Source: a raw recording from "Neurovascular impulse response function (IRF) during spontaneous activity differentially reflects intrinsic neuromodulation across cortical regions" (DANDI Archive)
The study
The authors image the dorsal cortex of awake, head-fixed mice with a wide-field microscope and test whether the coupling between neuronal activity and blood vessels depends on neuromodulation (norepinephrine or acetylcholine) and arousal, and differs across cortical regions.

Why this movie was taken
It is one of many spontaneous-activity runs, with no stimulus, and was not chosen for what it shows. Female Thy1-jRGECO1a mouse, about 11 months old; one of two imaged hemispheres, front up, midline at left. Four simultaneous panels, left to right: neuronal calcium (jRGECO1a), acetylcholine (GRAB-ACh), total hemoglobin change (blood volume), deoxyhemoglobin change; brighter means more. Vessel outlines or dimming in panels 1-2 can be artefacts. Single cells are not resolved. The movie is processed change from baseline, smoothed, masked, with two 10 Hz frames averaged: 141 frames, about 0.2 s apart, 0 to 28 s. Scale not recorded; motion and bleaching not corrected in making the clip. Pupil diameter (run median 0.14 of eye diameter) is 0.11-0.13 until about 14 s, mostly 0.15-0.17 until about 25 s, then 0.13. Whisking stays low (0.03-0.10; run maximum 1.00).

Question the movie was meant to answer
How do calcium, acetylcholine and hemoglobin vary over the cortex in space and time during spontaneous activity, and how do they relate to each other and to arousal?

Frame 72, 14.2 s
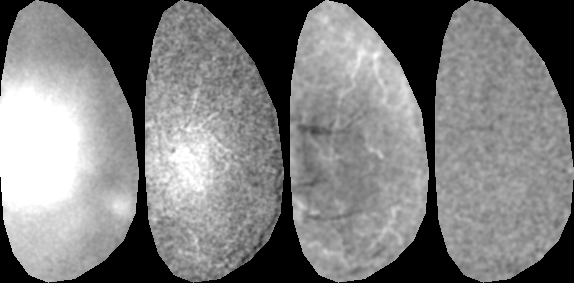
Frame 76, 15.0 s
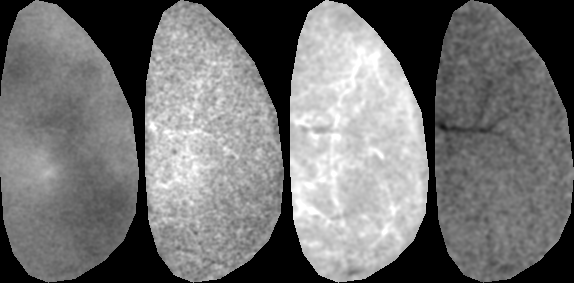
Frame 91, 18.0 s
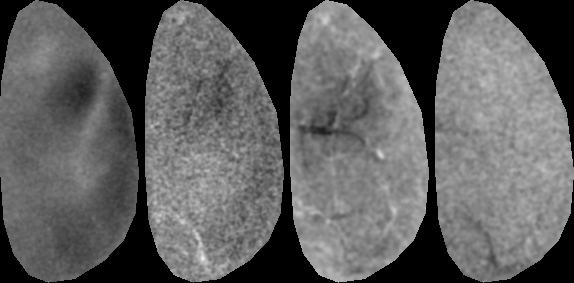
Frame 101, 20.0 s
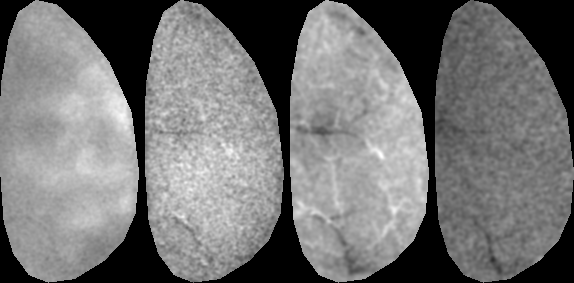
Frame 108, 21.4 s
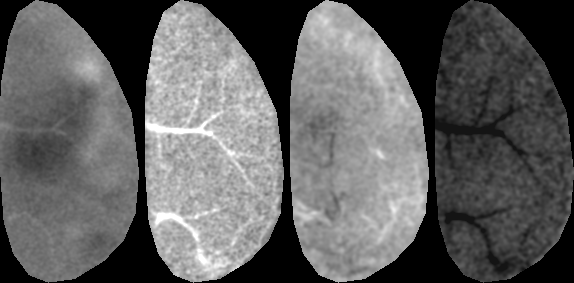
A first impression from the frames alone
Posterior vessels lose their blood-volume signal at the start of pupil dilation and regain it as dilation ends. Seen: posterior vessels are bright in total hemoglobin in nearly every frame to 13.6 s, dim by 14.2-14.4 s, and stay weak or patchy through the cycles of 15-24 s, even when central cortex fills strongly. They are full again at 24.4-26.4 s and fade at 26.8 s. The weak epoch roughly matches the dilated-pupil epoch (about 14-25 s), and the dimming comes too early to be a response to the 14.2 s discharge. Inference: posterior pial vessels may carry a slow, arousal-linked tone (for example noradrenergic constriction) separate from the fast, activity-following swings in central cortex. A sustained small brain shift or posture change could mimic this.

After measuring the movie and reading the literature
Rear brain vein abruptly loses blood-volume signal
In one resting mouse, the blood-volume signal of a large vein at the back of the cortex fell abruptly as a burst of brain activity and a small pupil dilation began, and stayed low for about ten seconds; whether arousal, body movement or an imaging artefact causes this is untested.

The tests that would settle the cause (registered raw frames with vein width, EMG, respiration, pressure) cannot be run on this material, and the pupil link rests on one episode in one mouse.

The back of the hemisphere drains through a large vein that stands out in deoxyhemoglobin. For 14 s this vein, like nearby arteries, holds more hemoglobin than its run average. At 14.0-14.2 s its contrast to flanking tissue collapses, and for ten seconds it averages -0.23 uM, against 0.77 before. The posteromedial artery falls too (0.83 to 0.24), the lateral artery little (0.74 to 0.57), and the large central vein not at all. So the first reader saw something real, but a vein is the main actor, it inverts rather than fades, and it recovers only partly.

The loss is abrupt and starts with the first global calcium burst, not before it. Further dips fall at bursts: 5 of 7 in this movie, though bursts before 14 s have little effect and one dip has no burst. This is too fast for ordinary hyperemia and probably for noradrenergic constriction.

Could processing have made it? Pair-averaging and smoothing cannot create a step in one vein. Unregistered motion and the oxy/deoxy computation could. Field-wide jitter exists, but shift and defocus terms explain 10-23% of the signal, shifts are ordinary at the dips, and the change is single-signed along the vein. Uncaptured tilt remains possible. The excerpt is 28 s chosen from the half of the run with most pupil change, so coincidence with one pupil episode is possible.

In a second run of this mouse, with a larger pupil, the vein is mostly below its run baseline and again has abrupt dips. Against my reading, pupil does not predict it there (r 0.03), it refills before the pupil shrinks, and burst locking fails by count (7 of 11, p 0.18), although a lag correlation gave p 0.03. Neither of two other mice with a posterior vein shows it; a third mouse lacks the vessel, and a central-vein dip there is motion.

Nearest known is the early hemoglobin loss of large draining and meningeal veins at locomotion onset. I favour the same process at small movements: in both runs the vein is modestly lower when the whisking trace is higher (r -0.49 and -0.42, p 0.04 each). Pressure, body movement and dural identity are inferences. What is left as new is the caudal vein, the lack of measured locomotion, and a low level sustained through a mildly aroused period. The source abstract mentions norepinephrine-associated vasoconstriction, not this; the paper itself could not be found.

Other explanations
(1) Motion, tilt, focus or vessel-specific unmixing error, about 30%. For: jitter is present; the vein is strongly absorbing and near the curved edge; 0.2 s is fast for blood volume; three quarters of the dip is in oxyhemoglobin, which the similar published system computes from the 525 nm image. Against: posterior shift plus defocus explain 10%, shift is ordinary at dips, maps are single-signed. Tilt not captured by my templates is not excluded without raw frames. (2) Slow noradrenergic constriction of posterior arteries, the first reader's proposal, about 12% as main cause. For: posteromedial and lateral arteries fall in the pupil epoch; the source abstract reports norepinephrine-associated vasoconstriction. Against: fast onset, vein dominant, no norepinephrine signal, no pupil correlation in the second run. It may add to the slow arterial part. (3) Unrelated slow vascular drift coinciding with one pupil episode, about 6%; this cannot be excluded for the pupil link itself. (4) Fluorescence leaking into reflectance, about 2%: would not follow one vein.

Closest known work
Nearest: PMC11931294 (opened; Eyre et al. 2025): draining veins of the sagittal sinus and meningeal veins lose HbT rapidly at locomotion onset (2343 events, 40 mice), before cortical HbT rises. Same: early, fast fall confined to large veins in awake mice. Different and left as new: no measured locomotion, a caudal vein, simultaneous calcium, a lowered level lasting about 10 s alongside pupil dilation, all in one mouse. That paper itself names arousal and pupil as things still to track and notes that very early vascular responses may be artefacts. PMC4181491 (opened; Gao and Drew abstract): most dural vessels constrict while pial vessels, veins included, dilate in locomotion; our vessel fits a dural rather than a pial vein on that basis. PMC11177117 (opened): similar sensors; nothing matching in passages read. PMC7758068 (opened for keywords only): arousal-state blood volume; nothing on vein collapse in passages read.

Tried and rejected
Claims dropped or narrowed: that dips follow calcium bursts in both runs (second run 7 of 11 bursts, p 0.18); dimming before the discharge; all posterior vessels alike; pupil as a moment-to-moment predictor in the second run, r 0.03; generalisation to other mice. Artefacts tested: paired-edge shift, posterior shift and defocus, clipping in the main movie; in the second run 16% of trunk pixels are near the low end of the display, so dip size there is underestimated. Searches for pressure and locus-coeruleus vessel papers gave nothing closer. A check failed on an import (redone as). A check used wrong calcium display ranges for two movies; correlations are unaffected.

